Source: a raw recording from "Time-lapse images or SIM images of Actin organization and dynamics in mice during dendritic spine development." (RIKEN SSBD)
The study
Dissociated mouse hippocampal neurons in culture co-express an F-actin probe and tagRFP-tagged VASP, an actin regulator, or a VASP deletion or mutant construct. They are imaged before, during and after transient latrunculin A, which sequesters actin monomers. There is one recording for each of five constructs.

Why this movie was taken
It is the unmutated tagRFP-VASP reference for the set. It also received the drug, and there is no untreated movie. All panels show the same field of dendrites. Top left: Lifeact-EGFP (F-actin). Top right: tagRFP-VASP. Bottom left: an unidentified label, probably a cell-filling volume marker. Bottom right: merge of Lifeact (green) and VASP (magenta), overlap white. Channel identities are inferred. Each panel is 82 µm wide (0.16 µm per pixel). There are 35 frames, listed as 61.2 s apart (nominally 0 to 35 min), but true spacing and any pauses are unverified. Dose, times of drug addition and washout, and culture age are unknown, as is whether images are single planes or projections. Each channel has its own fixed contrast, so brightness cannot be compared between panels; no bleach correction was applied. Thin black margins probably come from drift alignment.

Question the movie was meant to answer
How do F-actin and VASP in dendritic spines behave before, during and after transient latrunculin A treatment?

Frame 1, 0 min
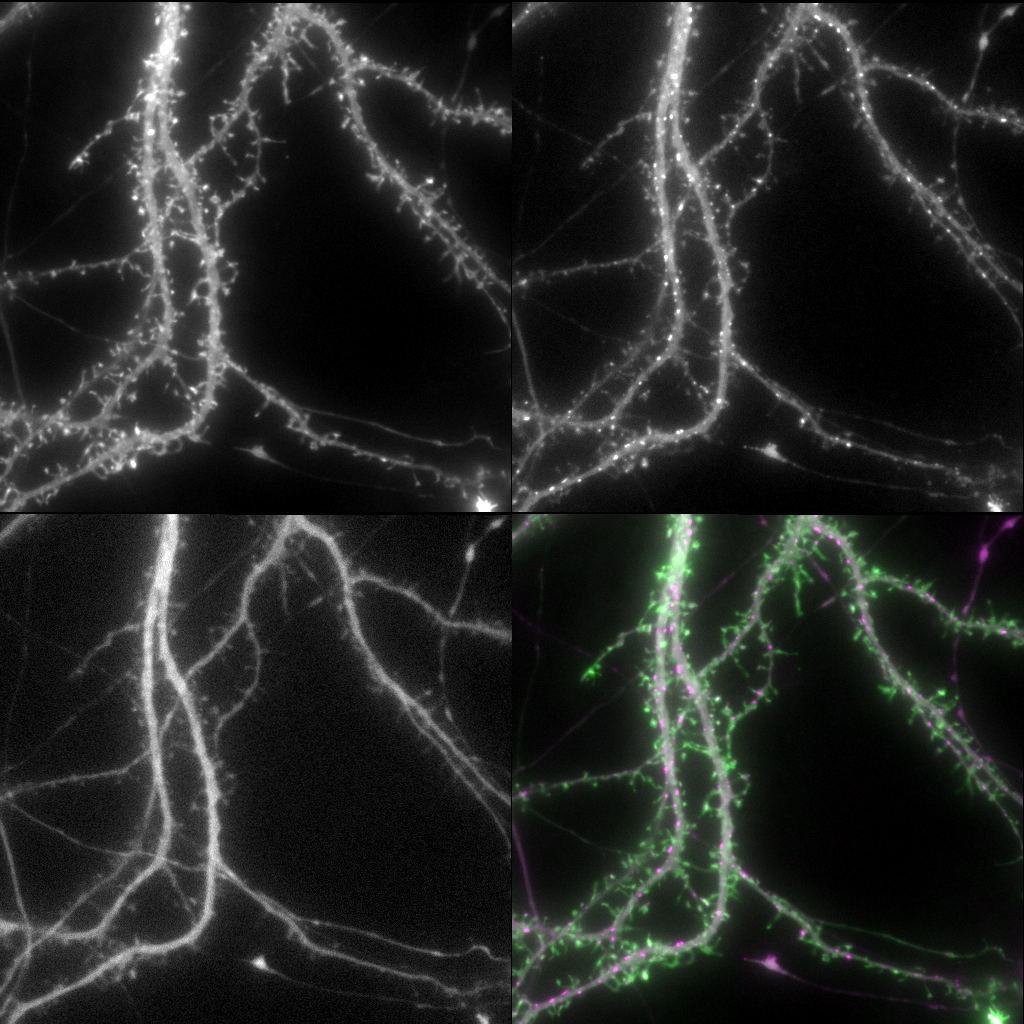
These hippocampal dendrites carry their actin mostly in small protrusions, a mix of thin filopodia and stubbier, headed spines, which suggests neurons still building synapses. Lifeact picks out F-actin in these protrusions strongly, whereas the probable volume marker fills the shafts and barely shows them, so the Lifeact signal there reflects real enrichment of filaments rather than cytoplasm volume.

In spines, filaments are known to turn over within about a minute, adding monomers mainly at barbed ends near the membrane and losing them elsewhere. VASP binds barbed ends and filament sides, supports elongation and slows capping. Latrunculin sequesters monomers, so filaments that keep disassembling are not replaced; washout then tests where and how fast actin regrows, and whether VASP follows it.

The actin looks intact, as expected before drug, although the time of addition is unknown: protrusions are dense, with bright heads. VASP is diffuse in the shafts and present faintly in many protrusions, but its brightest spots lie along the shafts without matching Lifeact peaks. Those spots could be VASP clusters, vesicle-associated protein or tagRFP aggregates; if they persist when F-actin falls, they probably do not depend on it. A few thin, probably axonal processes carry VASP with little Lifeact.

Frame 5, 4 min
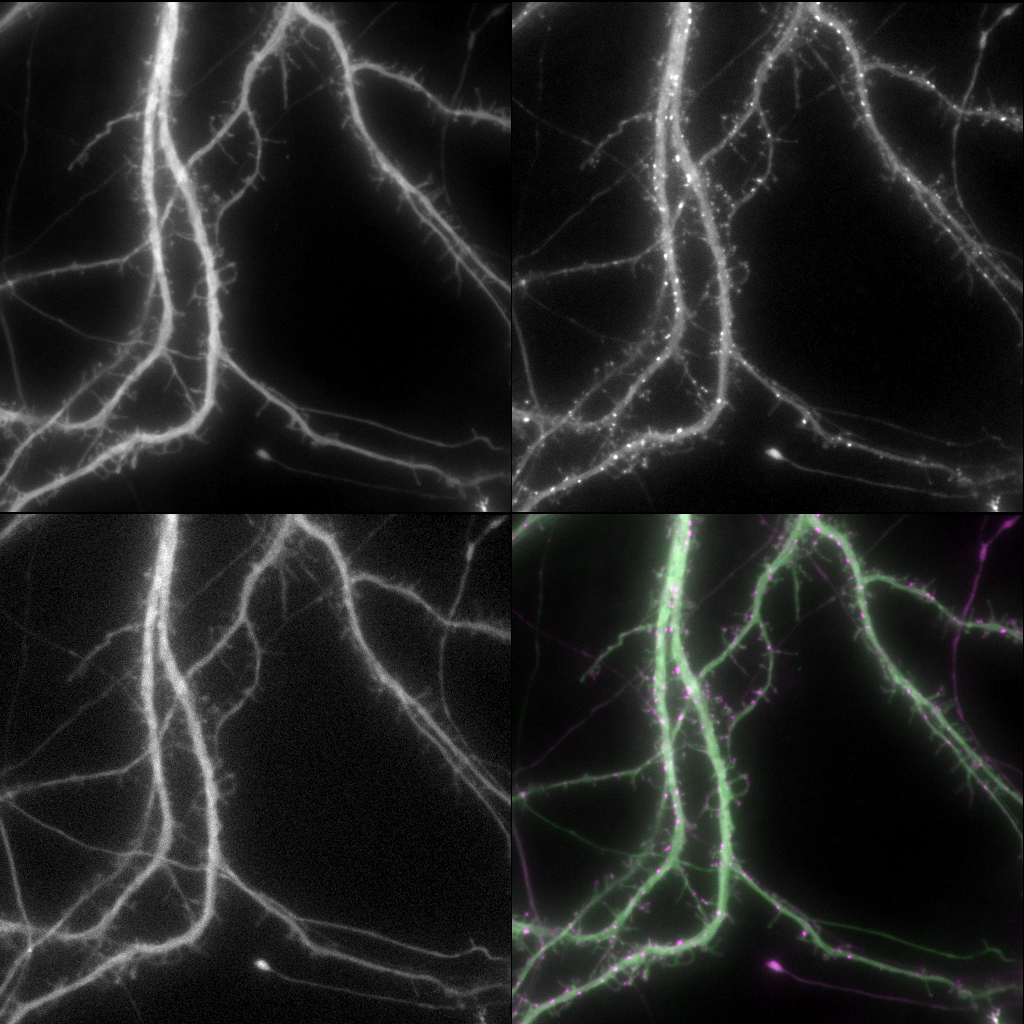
Latrunculin has now evidently taken hold. Lifeact enrichment holds through 2 min, then spine heads fade and shafts brighten slightly at 3 min; by 4 min protrusion contrast has fallen to less than half and Lifeact looks much like the volume marker. Filaments in the protrusions probably kept disassembling without replacement, freeing the probe to spread through the cytoplasm, so brighter shafts need not mean more F-actin there. Bleaching would not redistribute the signal this way.

VASP neither leaves with the actin nor gathers as it goes. Its contrast in protrusions falls only about 15%, little more than the volume marker's, so some of the dip may simply be thinner protrusions. What remains looks spotted, often near tips, and most of the original shaft spots persist, so those probably do not need bulk F-actin. The protrusion spots may be VASP held by membrane or postsynaptic partners, or on short residual filaments that Lifeact does not reveal.

Many thin protrusions and loops still stand, so filament loss outpaces loss of shape. The isolated, probable growth cone retracts its spread edge into a compact bulb, losing about 40% of its area, and a spiky, very actin-rich structure near the ends of the distal neurites breaks up, as expected when peripheral actin fails.

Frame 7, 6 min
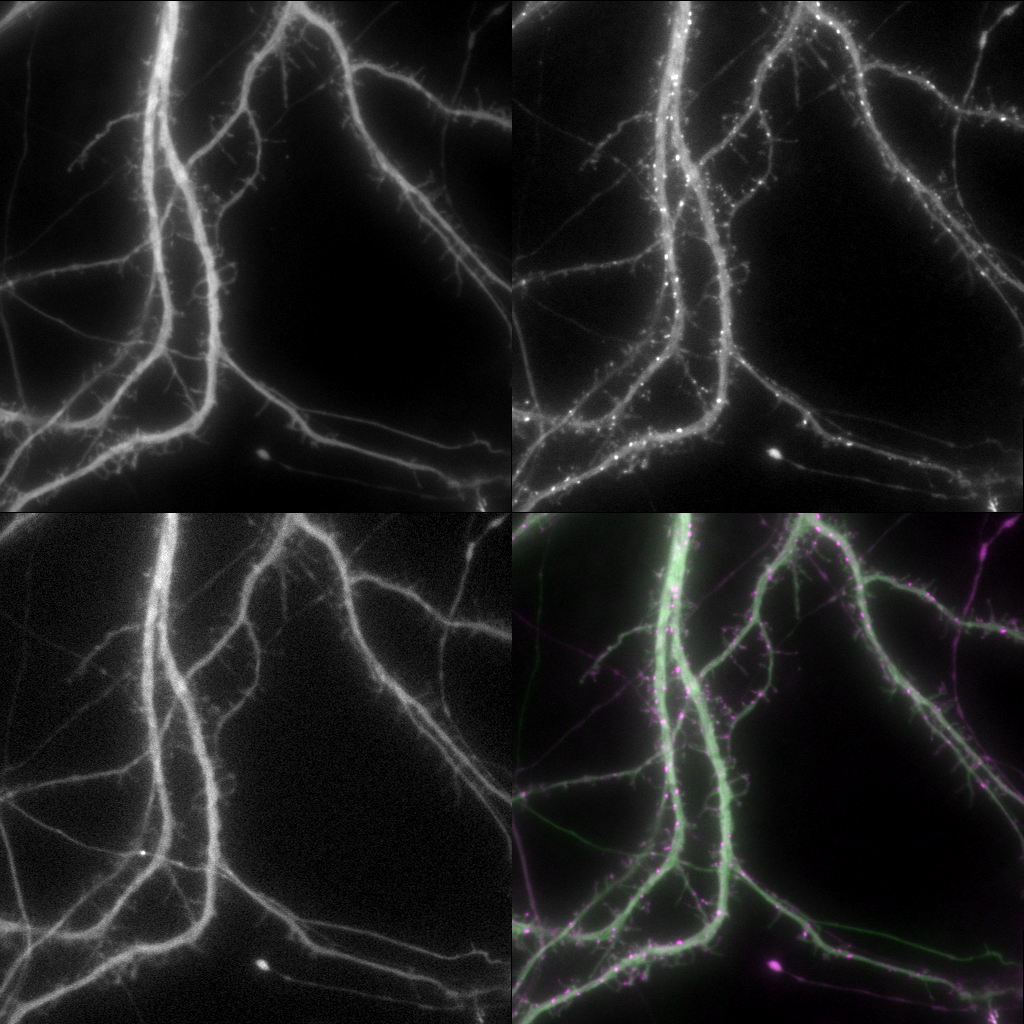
The dendrites have settled into a drug-held plateau: the fast loss of filaments is over, and there is no sign yet of actin regrowth. Lifeact still fills the shafts much like the volume marker, with no bright heads returning, so latrunculin is probably still holding the monomer pool below what barbed ends need to elongate.

VASP keeps its spotted pattern in and beside the shafts, including many spots in protrusions. Clusters that outlast bulk F-actin by minutes are unlikely to be just a passing by-product of disassembly. They fit VASP anchored to membrane or scaffold partners, though short, stable filaments below Lifeact detection remain possible. Individual shaft spots shift or change brightness between frames, so some may be mobile, vesicle-associated protein.

The thin protrusions and loops mostly keep their shape, probably supported by membrane tension balance, adhesion or residual actin, and the retracted growth-cone bulb does not respread.

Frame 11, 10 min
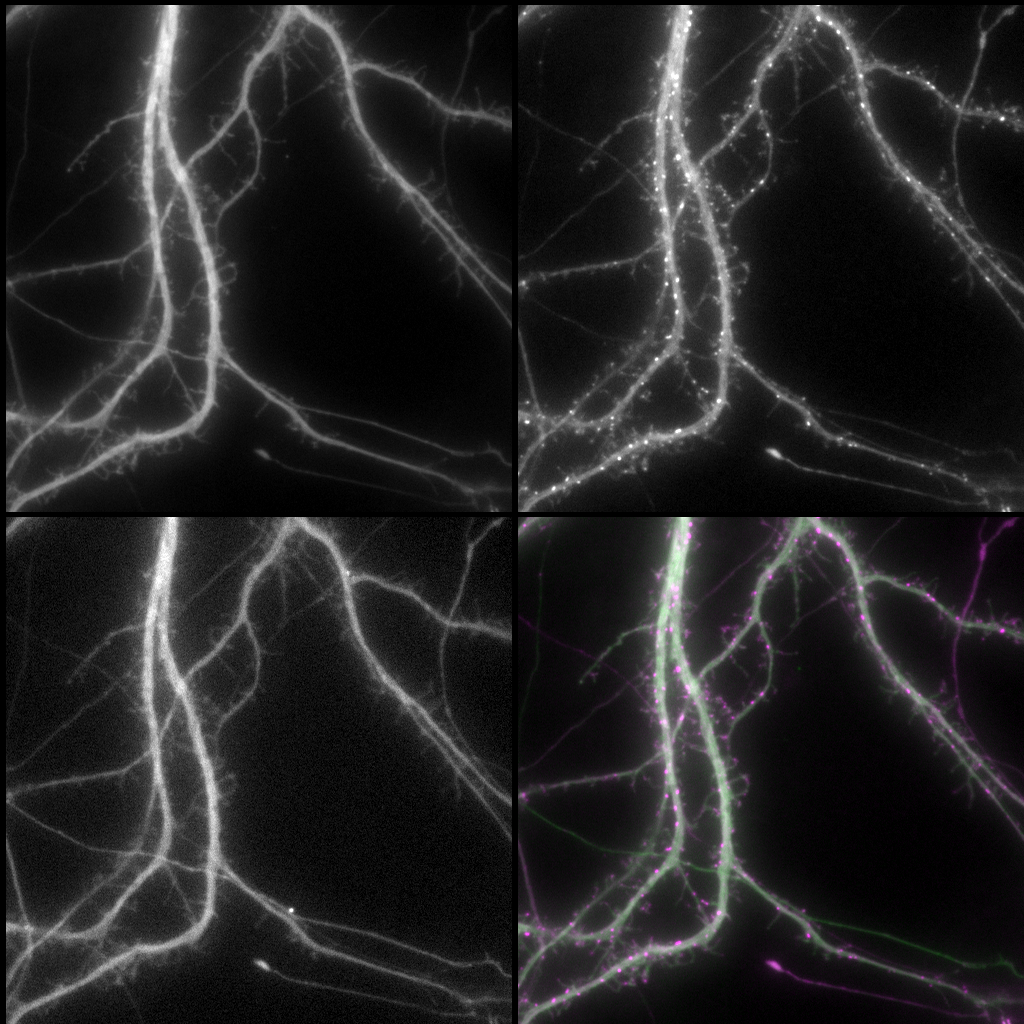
The dendrites stay on the drug-held plateau through 10 min, although the drug is probably being exchanged at the end of this interval. Lifeact remains spread through the shafts much like the volume marker, without bright spine heads, so bulk filament assembly has not resumed. All three signals dim together until 8 min and brighten again by 10 min, which points to illumination or focus rather than filament loss or steady bleaching. The field jumps about 1.4 µm at 10 min, and the four companion recordings jump at the same frame number, so a planned medium exchange, perhaps washout, is likely though not proven.

VASP spots persist in and beside the shafts, including in protrusions, but are no stronger than before drug. Something other than bulk F-actin may retain them; latrunculin-resistant filaments could still contribute.

The distal neurites lose their slack: from about 7 min a kink and its side twig slide some 3 µm outward and the bends flatten. The neurites are probably being drawn distally as actin-based contraction or anchorage fails; axons are known to hold contractile tension through actin and myosin [PMC5660205].

The probable growth cone keeps its compact bulb until 9 min, then becomes dimmer and more tapered, also in the volume marker, so its shape itself changes.

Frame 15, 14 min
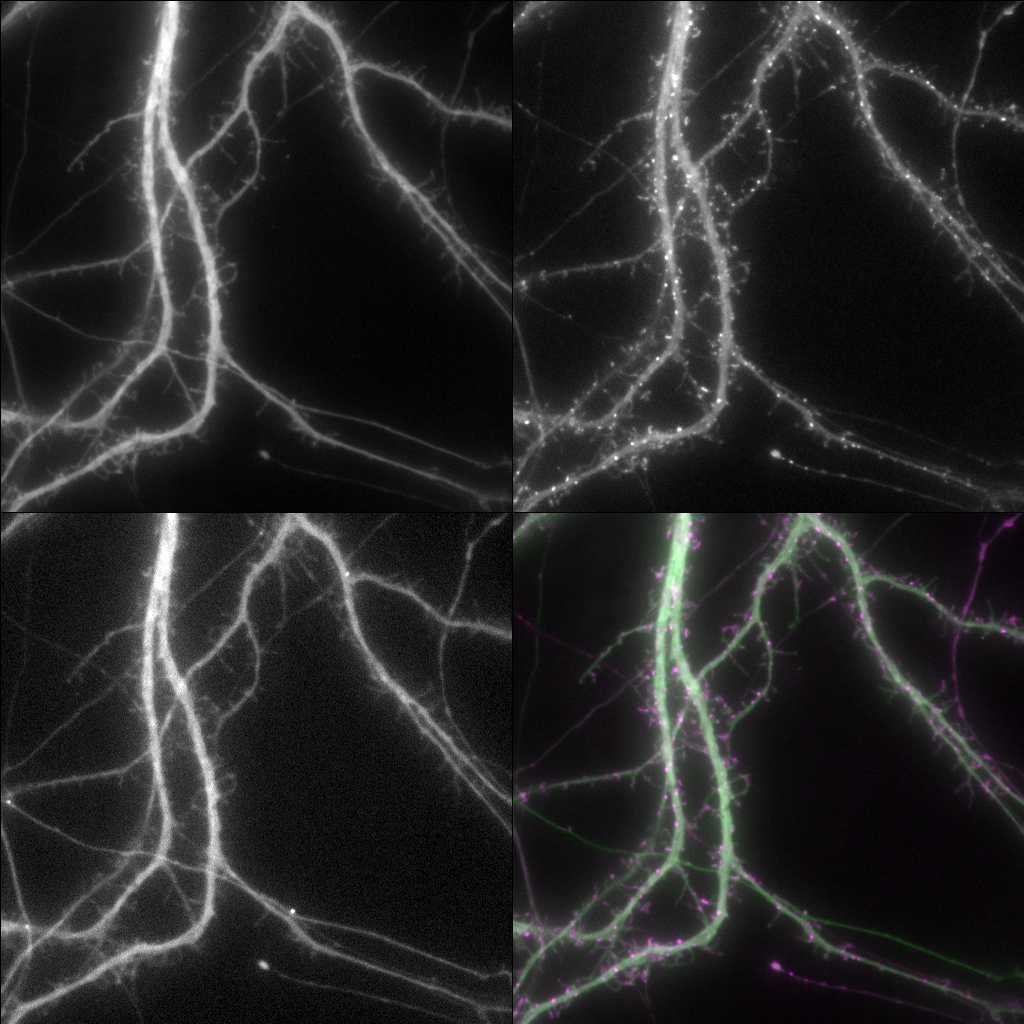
The dendrites still show no return of actin, yet VASP begins to recover in the protrusions. Lifeact fills the shafts much like the volume marker, with no bright spine heads, so bulk filament assembly probably remains blocked. This does not exclude an exchange of medium at 10 min, because latrunculin must leave the cells and release monomers before filaments can regrow.

VASP contrast in protrusions climbs from about 80% of its starting level at 11 min to about 95% at 14 min, with spots and short rods standing out more clearly, while the volume marker there stays flat. VASP could be rebinding barbed ends too sparse for Lifeact to reveal, or membrane and postsynaptic partners. Shaft spots come and go individually but stay about as numerous, so there is no sign that VASP simply moves from shaft to protrusion.

The distal neurites continue to straighten, their kink now about 5 µm outward of its starting position, so whatever draws them outward still outweighs their contraction or anchorage.

The probable growth cone shrinks further into a small, round bulb instead of respreading, and its neurite looks more beaded in VASP by 14 min. Continued collapse after loss of cortical actin support would fit.

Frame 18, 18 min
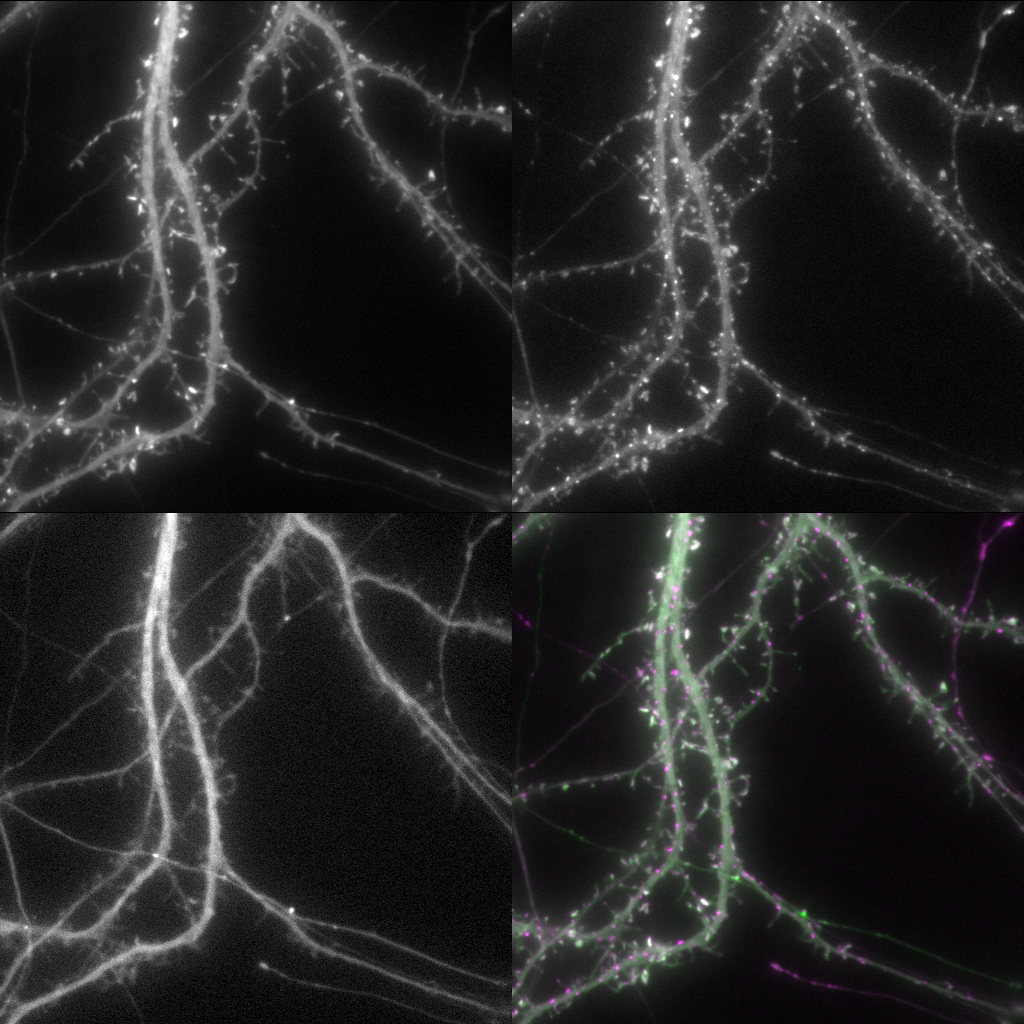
Filament assembly has restarted in the spines, probably because latrunculin has been washed out. VASP leads: its contrast in protrusions passes its starting level at 15 min and is about a quarter above it at 16 min, when Lifeact is still mostly spread through the shafts and only just beginning to rise. By 18 min Lifeact has concentrated in many spine heads and short protrusions to nearly its starting contrast, as expected if free probe binds newly grown filaments, and VASP peaks at about 30% above its start. The volume marker gains only about 10% there, so some protrusions may be refilling, but focus or volume cannot explain the actin rise.

Regrown actin overlaps VASP in many protrusions, and VASP was enriched there before Lifeact recovered. VASP may therefore mark, or help elongate, barbed ends that grow once monomers are freed, though sparse residual filaments could have recruited it first. This order does not show that VASP is required. VASP shaft spots without matching Lifeact remain, so not every VASP cluster seeds actin.

The distal neurites are now almost perfectly straight, their bends drawn out toward the distal end. The probable growth cone has not respread, so spine actin recovers faster than its shape does.

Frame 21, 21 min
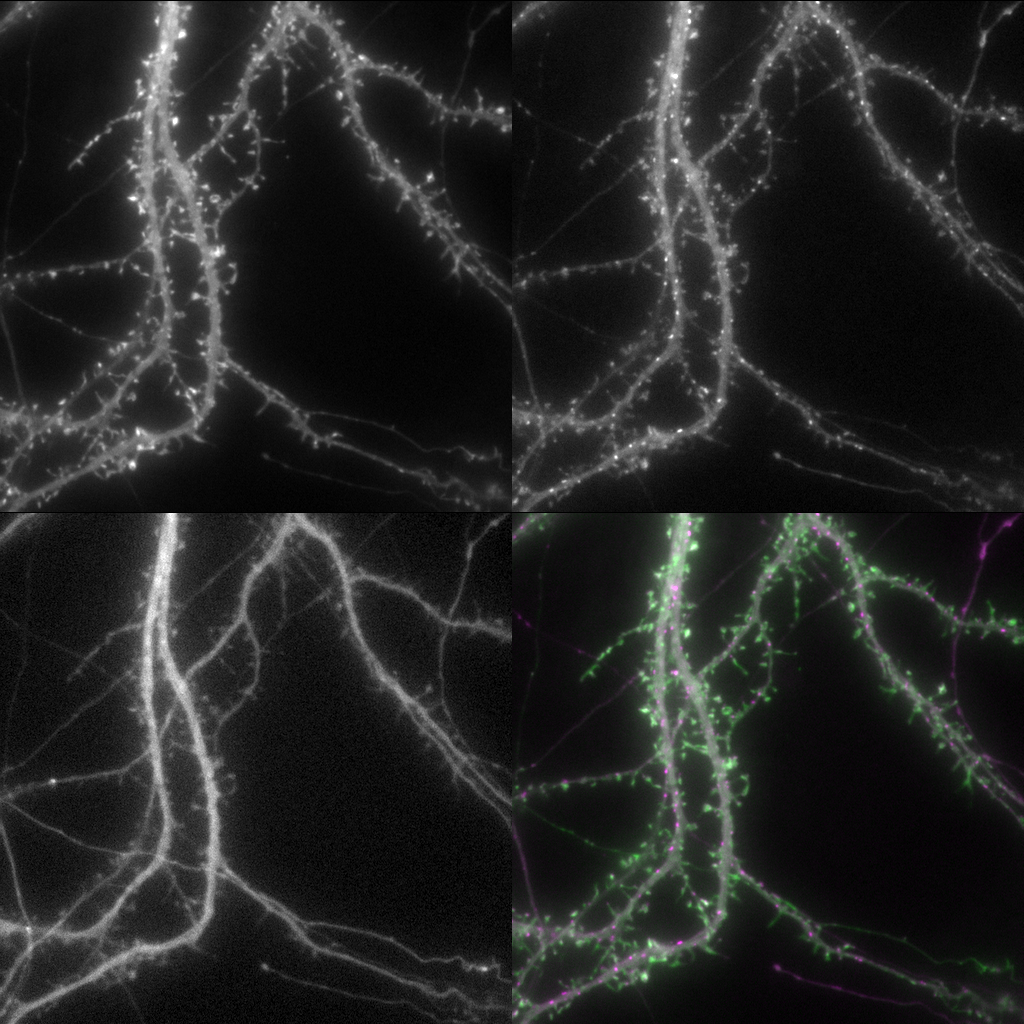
Actin assembly now spreads across the dendritic protrusions, while VASP leaves them. Lifeact enrichment extends from the early-recovering heads into many small protrusions, filopodia and loops, and its overall contrast regains its starting level by 19 min and then levels off. The volume marker in protrusions also returns to about its starting level, so they refill with cytoplasm as well as filaments. Some spiky protrusions look longer, but existing ones refilled with filaments could look similar.

Over the same minutes, VASP spots in protrusions fade steadily, from about 30% above their starting contrast to about 5% above it, though many shaft spots persist, so bleaching alone is unlikely. VASP's strong clustering therefore accompanies the onset of regrowth rather than scaling with F-actin. Clusters may disperse as VASP exchanges onto growing filaments, or as capping proteins occupy barbed ends; these frames cannot separate the two.

The distal neurites turn from straight to wavy by 19 min, just as actin returns, and by 20 to 21 min the kink that had been drawn outward is sliding back. The neurites had probably been drawn out under drug, so that returning contraction or elastic recoil of the distal end leaves slack that buckles; lost adhesion or fluid movement is also possible.

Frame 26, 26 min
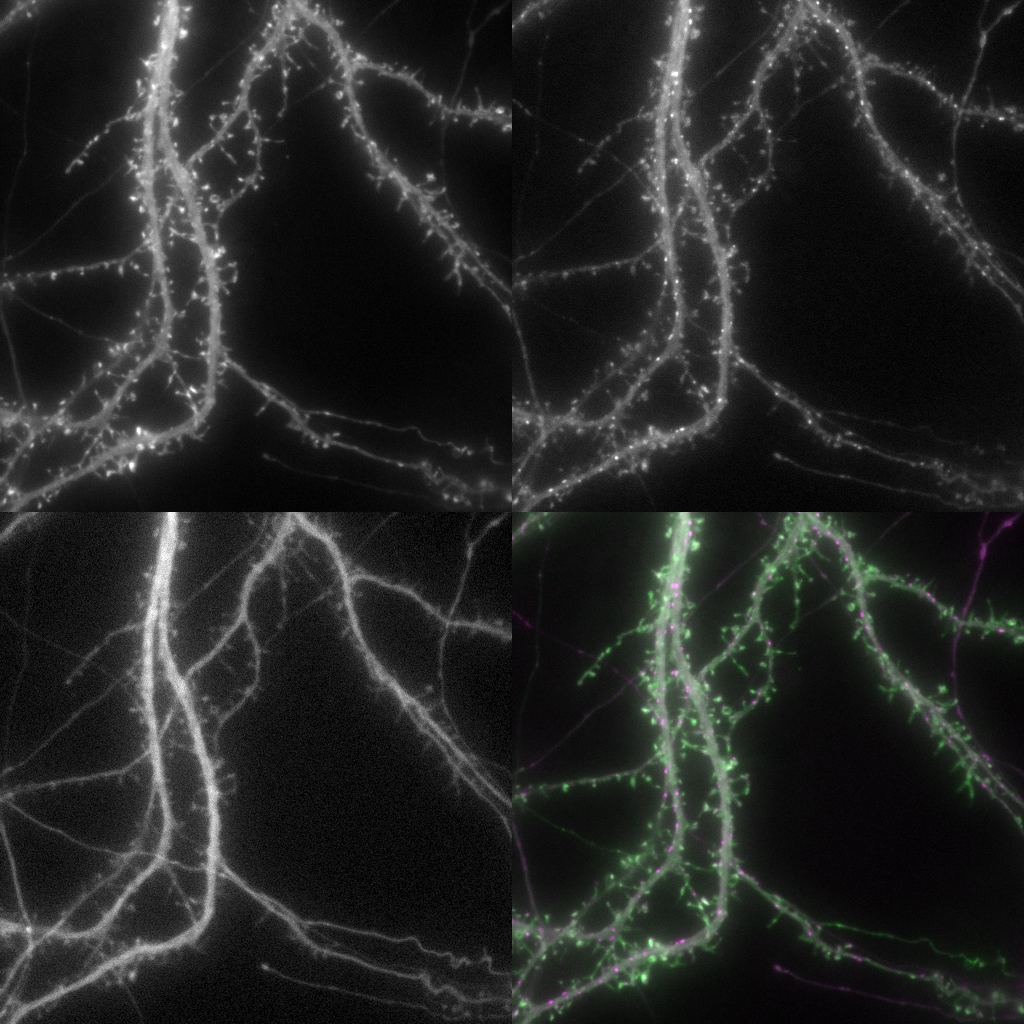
Spine actin has moved from rapid recovery into a new steady state, with individual protrusions still remodelling. Lifeact stays concentrated in heads and short protrusions relative to the shafts, with no further field-wide gain, so assembly and disassembly are probably near balance again. Some actin-rich sites, including a bright head on the separate dendrite, which loses about a quarter of its intensity, and a bridge between the paired dendrites, fade while many neighbours stay bright. Local filament turnover would fit better than uniform bleaching, although small focus shifts may contribute. Actin along the loop beside one shaft becomes patchy, giving it a more forked look, but the volume marker is too faint there to say that the loop itself opens.

VASP in protrusions reaches its lowest level since regrowth, about its pre-drug level, at 22 to 23 min, then edges up by less than 10% by 26 min as their actin persists. The intense clustering seen as regrowth began does not return; maintaining regrown actin does not visibly require it, though modest VASP remains.

The distal neurites buckle further in both Lifeact and the volume marker, while their kink continues to slide back toward its original position. Shortening of the end-to-end distance, by contraction or recoil, therefore probably drives the buckling.

